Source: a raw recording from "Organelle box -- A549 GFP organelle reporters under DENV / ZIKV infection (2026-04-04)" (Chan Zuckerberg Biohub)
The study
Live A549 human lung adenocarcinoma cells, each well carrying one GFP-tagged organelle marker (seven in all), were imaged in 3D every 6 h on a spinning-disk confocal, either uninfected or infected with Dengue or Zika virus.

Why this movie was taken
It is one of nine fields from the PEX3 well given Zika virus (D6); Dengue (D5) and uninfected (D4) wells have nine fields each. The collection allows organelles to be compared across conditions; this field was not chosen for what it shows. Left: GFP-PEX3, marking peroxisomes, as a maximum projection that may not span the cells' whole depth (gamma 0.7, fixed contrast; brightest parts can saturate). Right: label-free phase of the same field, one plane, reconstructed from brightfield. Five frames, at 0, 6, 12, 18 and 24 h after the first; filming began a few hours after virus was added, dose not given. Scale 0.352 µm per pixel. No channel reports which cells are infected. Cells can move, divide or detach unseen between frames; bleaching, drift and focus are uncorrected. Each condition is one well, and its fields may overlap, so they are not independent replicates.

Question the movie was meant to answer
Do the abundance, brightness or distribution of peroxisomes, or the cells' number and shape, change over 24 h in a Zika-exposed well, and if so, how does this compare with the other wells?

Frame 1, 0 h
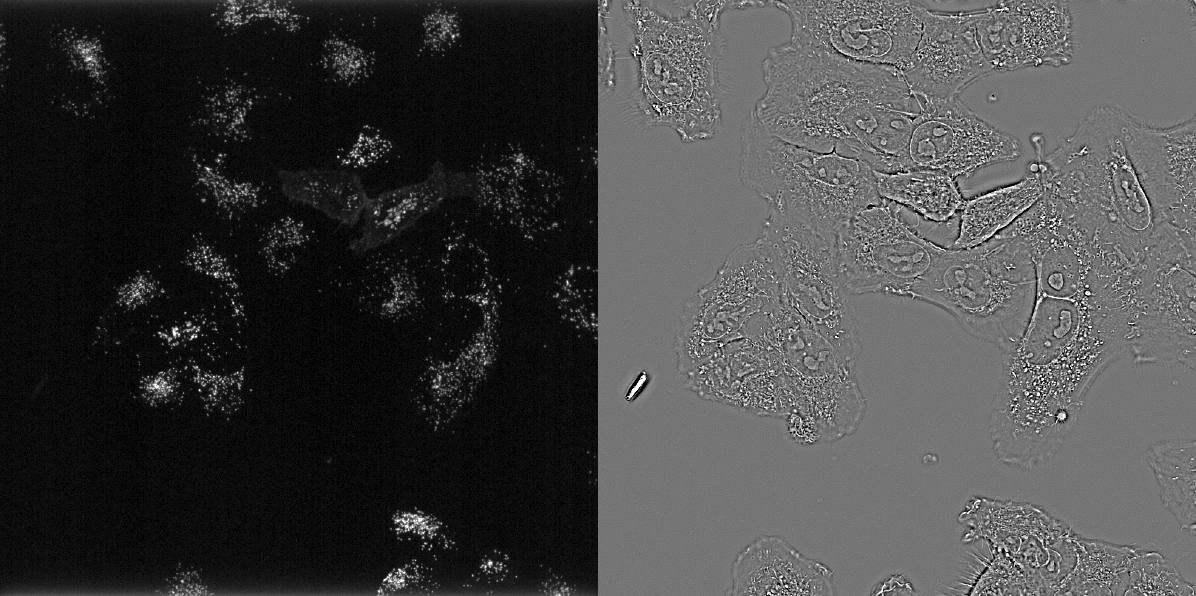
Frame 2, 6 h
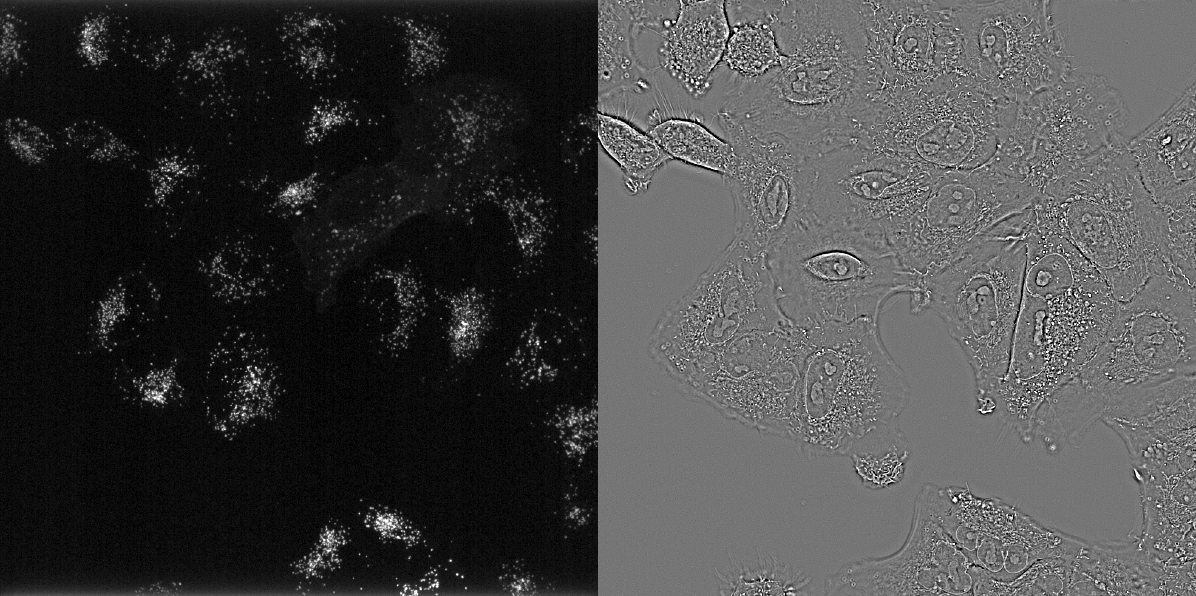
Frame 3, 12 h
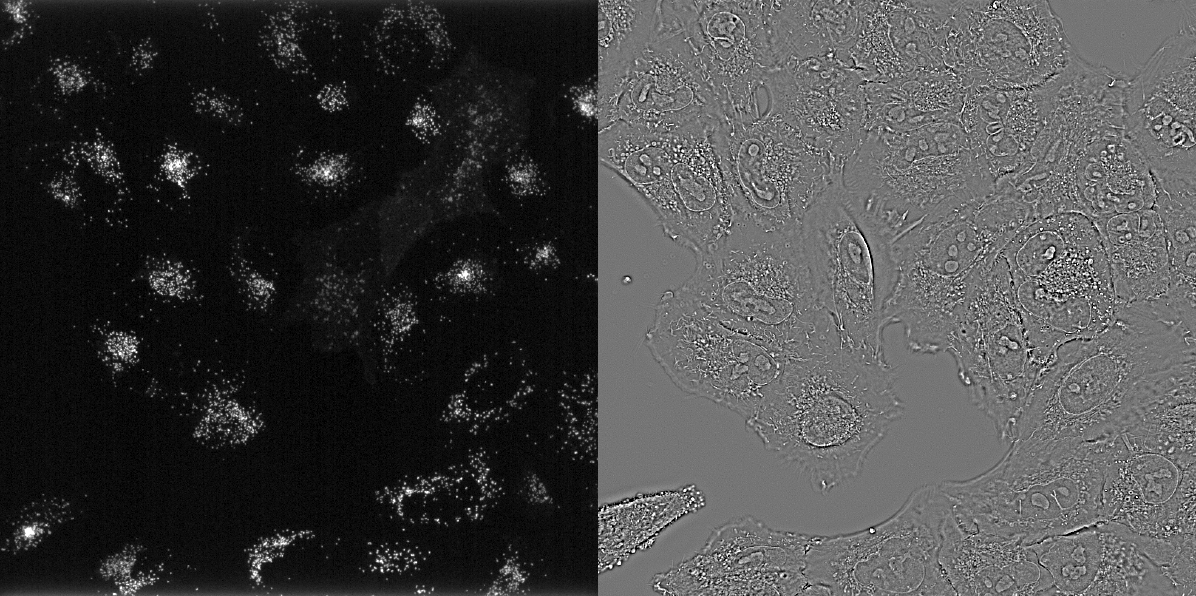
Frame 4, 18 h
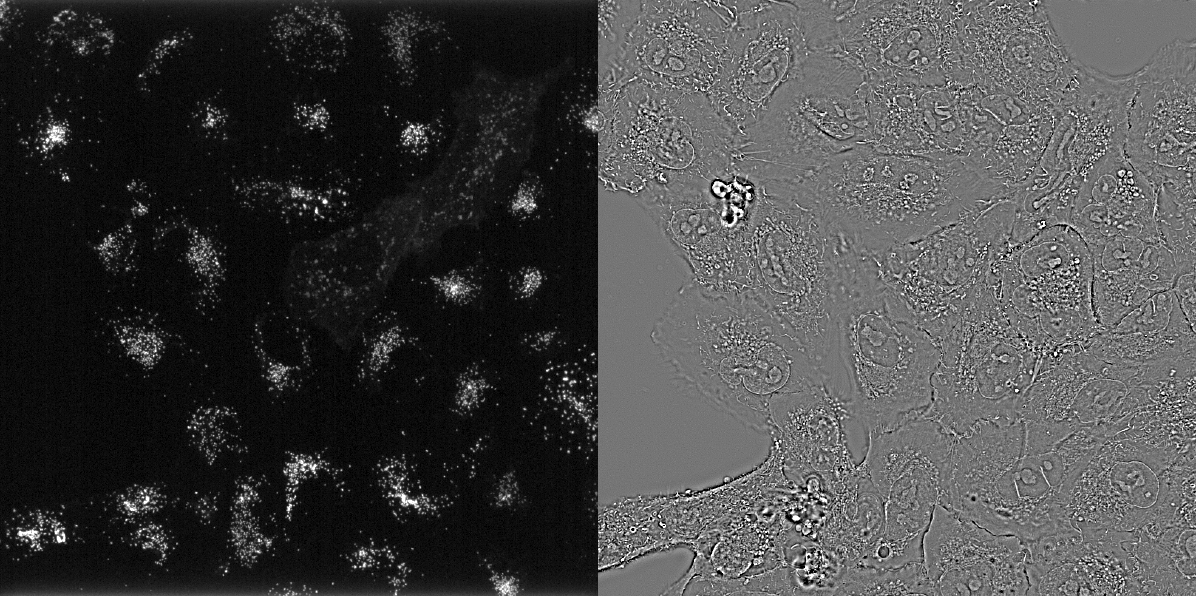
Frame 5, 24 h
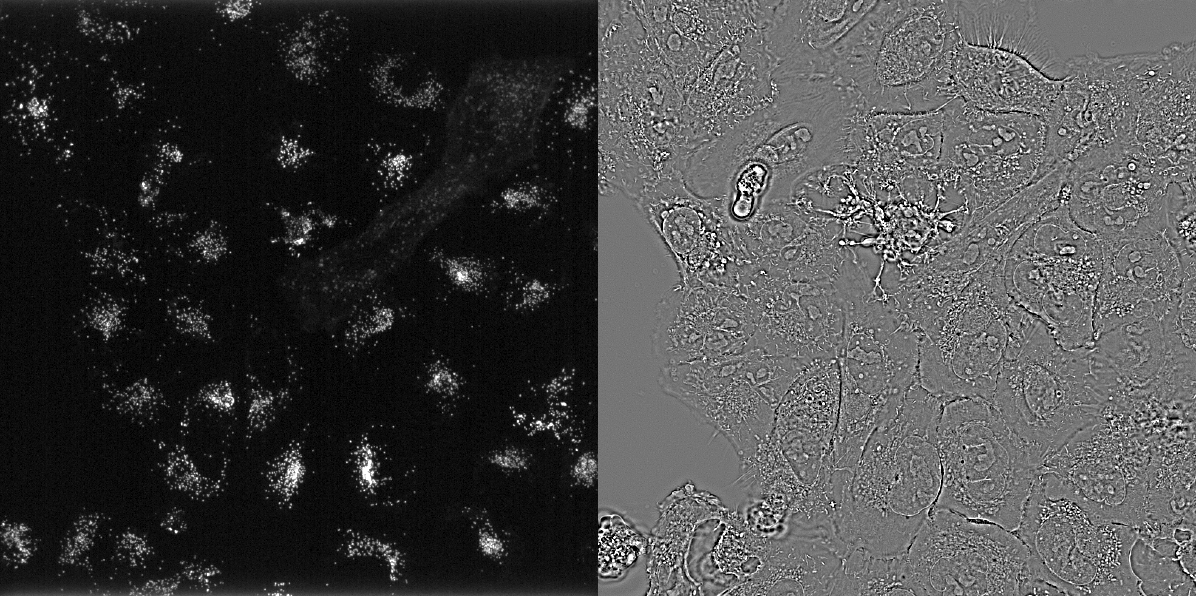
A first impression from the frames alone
A neighbouring pair keeps cell-wide PEX3 haze while its peroxisomal puncta stay dim and fade. Frames: two adjoining cells carry haze at every time point. One probable 0 h precursor has bright puncta; from 6 h both have weak puncta, faintest at 24 h. Haze persists as the cells flatten and then narrow, and equally flat neighbours lack it. Inference: excess PEX3 may sit in the ER, mitochondria or another membrane, or GFP may be cleaved free. Losing puncta while keeping haze could mean a failing docking/import cycle or pexophagy, since other work links excess PEX3 to pexophagy. A shared state in neighbours suggests inheritance through a division. A fainter hazy patch in an uninfected field argues that Zika is not required.

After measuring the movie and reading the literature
Two odd cells glow all over, puncta dim
In one of six fields examined, two touching cells glow faintly green all over from the first frame and from 6 h have dimmer spots than the average of their neighbours, but they do not clearly lose spots; why they differ is untested, and an unusual or stray pair of cells is the likeliest reason.

Nothing here identifies the GFP in these cells or tests a mechanism: there is no peroxisome stain, second marker, 3D stack or infection readout. What is seen is two touching cells, in one of six fields, with a cell-wide GFP haze in 5 of 5 frames. Haze is 8.5-20.5 units above local background, where four sampled flat-neighbour spots are near background.

From 6 h their puncta are dim: median 37-54 against 108-120 for all other puncta pooled. Neighbours were not compared one by one, and dim haze-free cells occur elsewhere. Fading is not clear loss. In the lower-left cell count (55 to 132) and summed signal (59 to 118) rise. In the upper-right cell the brightest puncta dim strongly (90th percentile 293 to 77), the sum falls 170 to 142, and the count rises 57 to 122. That pattern is more, dimmer puncta, but compact 0 h cells undercount, and the 0-to-6 h link is unproven, with a possible third hazy cell at 0 h.

The haze pattern is mixed. One nucleus is dimmer than lamella at 6 and 18 h and equal to one of two lamella samples at 12 h, which disfavours free GFP. Overlap spots, picked by eye, roughly add. Yet haze is weaker near outlines, shows no consistent rim, and falls per pixel as the lower-left cell spreads, which does not favour a pure surface signal. The compartment stays open.

Projection could not make haze in two cells and spare equally flat neighbours. It could hide thickness, merge puncta in compact cells, brighten overlaps and distort summed signal; if the projection missed part of the depth, puncta could also look dim.

A similar pair appears in 0 of 5 other movies, including 0 of 2 from the same well. The survey missed compact haze at 0 h in the main movie. Uninfected_7 has one or two puncta-poor patches of comparable survey brightness, possibly a different thing.

Best explanation, inferred at about 70%: a pre-existing oddity in these cells, either atypical PEX3 expression or stray cells of another of the seven lines. Neither half is favoured. Failing import or pexophagy is not supported, since one cell gains puncta and reported PEX3 pexophagy clusters peroxisomes. A Zika effect is unlikely but not excluded.

The record has no paper. The nearest result opened is PMC4172262: highly expressed PEX3-GFP reaches mitochondria, or the ER if directed there. Left as new is only a 24 h cell-wide haze, not visibly mitochondrial, in two neighbours. The archive's LAMP1 field, the 3D stack and PMP70/LAMP1 staining would decide.

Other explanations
1. Failing PEX3 docking/import or pexophagy under way (about 7%). For: B's brightest puncta dim and its sum falls 17%; PEX3 overexpression induces pexophagy. Against: A's count and sum rise, B's count rises, and reported PEX3 pexophagy shows clustered peroxisomes whereas these are dispersed. No flux or import test is possible here.
2. Zika effect (about 5%). For: Zika-exposed well; flavivirus capsid lowers peroxisome abundance. Against: present in the first frame, two cells only, 0 of 2 other Zika fields; puncta-poor haze also occurs in uninfected_7. Infection is unread, and filming began hours after virus, so it is not excluded.
3. Thickness, autofluorescence or display artefact (about 3% for this pair). For: haze per pixel is higher when A is compact and toward cell interiors. Against: sampled flat neighbours are near background and haze stays after spreading. Autofluorescence or an untagged cell is plausible for the uninfected_7 patches.
Separate questions, not exclusive of these:
4. Free or cytosolic GFP as the form of the haze (about 20%). For: smooth, no rim, dimmer at edges. Against: the one nucleus measured is dimmer than or equal to lamella, where free GFP should enter; nucleus-excluded cytosolic fusion remains open.
5. Identity swap between 0 and 6 h (about 20%): would remove B's apparent drop from bright to dim puncta, not the haze.

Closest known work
Nearest, PMC4172262 (opened, passages read): same, PEX3-GFP in human cells is peroxisomal but also on mitochondria in the few high expressers, and ER-directed PEX3 appears in the ER when highly expressed; differs, HeLa transient transfection, identified compartment. Left as new: only that two neighbouring A549 reporter cells keep a cell-wide, not visibly mitochondrial haze for 24 h; that it is PEX3 at all is unproven.
PMC8147788 (review, opened, passages read): PEX3 overexpression induces pexophagy (citing Yamashita 2014, not opened) with ubiquitinated clustered peroxisomes; here puncta are dispersed and not clearly lost.
PMC8874546 (opened, passages read): Zika capsid lowers peroxisome abundance in A549; capsid transfection with PMP70 staining, no PEX3 haze.
PMC13193097 (opened, passages read): LAMP1 reaches lysosomes largely via the surface and recycles there; bears only on the stray-line reading.
PMC5064655 (opening only): human PEX3 inserts into the ER.

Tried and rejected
An automated mask merged neighbours at 0 and 24 h and failed at 24 h; those values were discarded for hand-drawn outlines, except B at 6 h. A check ended with an error after its samples had printed. The edge profile gave no consistent rim, so plasma membrane is not claimed. Nucleus was measured for A only, at positions judged from phase. Projected haze sums (A 55/133/89/118/127, B 71/168/267/194/176, thousands) rise about 2.3-2.5-fold from 0 to 24 h; not read as protein amount, since a maximum projection does not conserve signal. Not run: cell-by-cell neighbour comparison, second tracing of outlines, LAMP1 field (not available). Two LAMP1 searches found no image of a LAMP1 reporter line with surface haze.

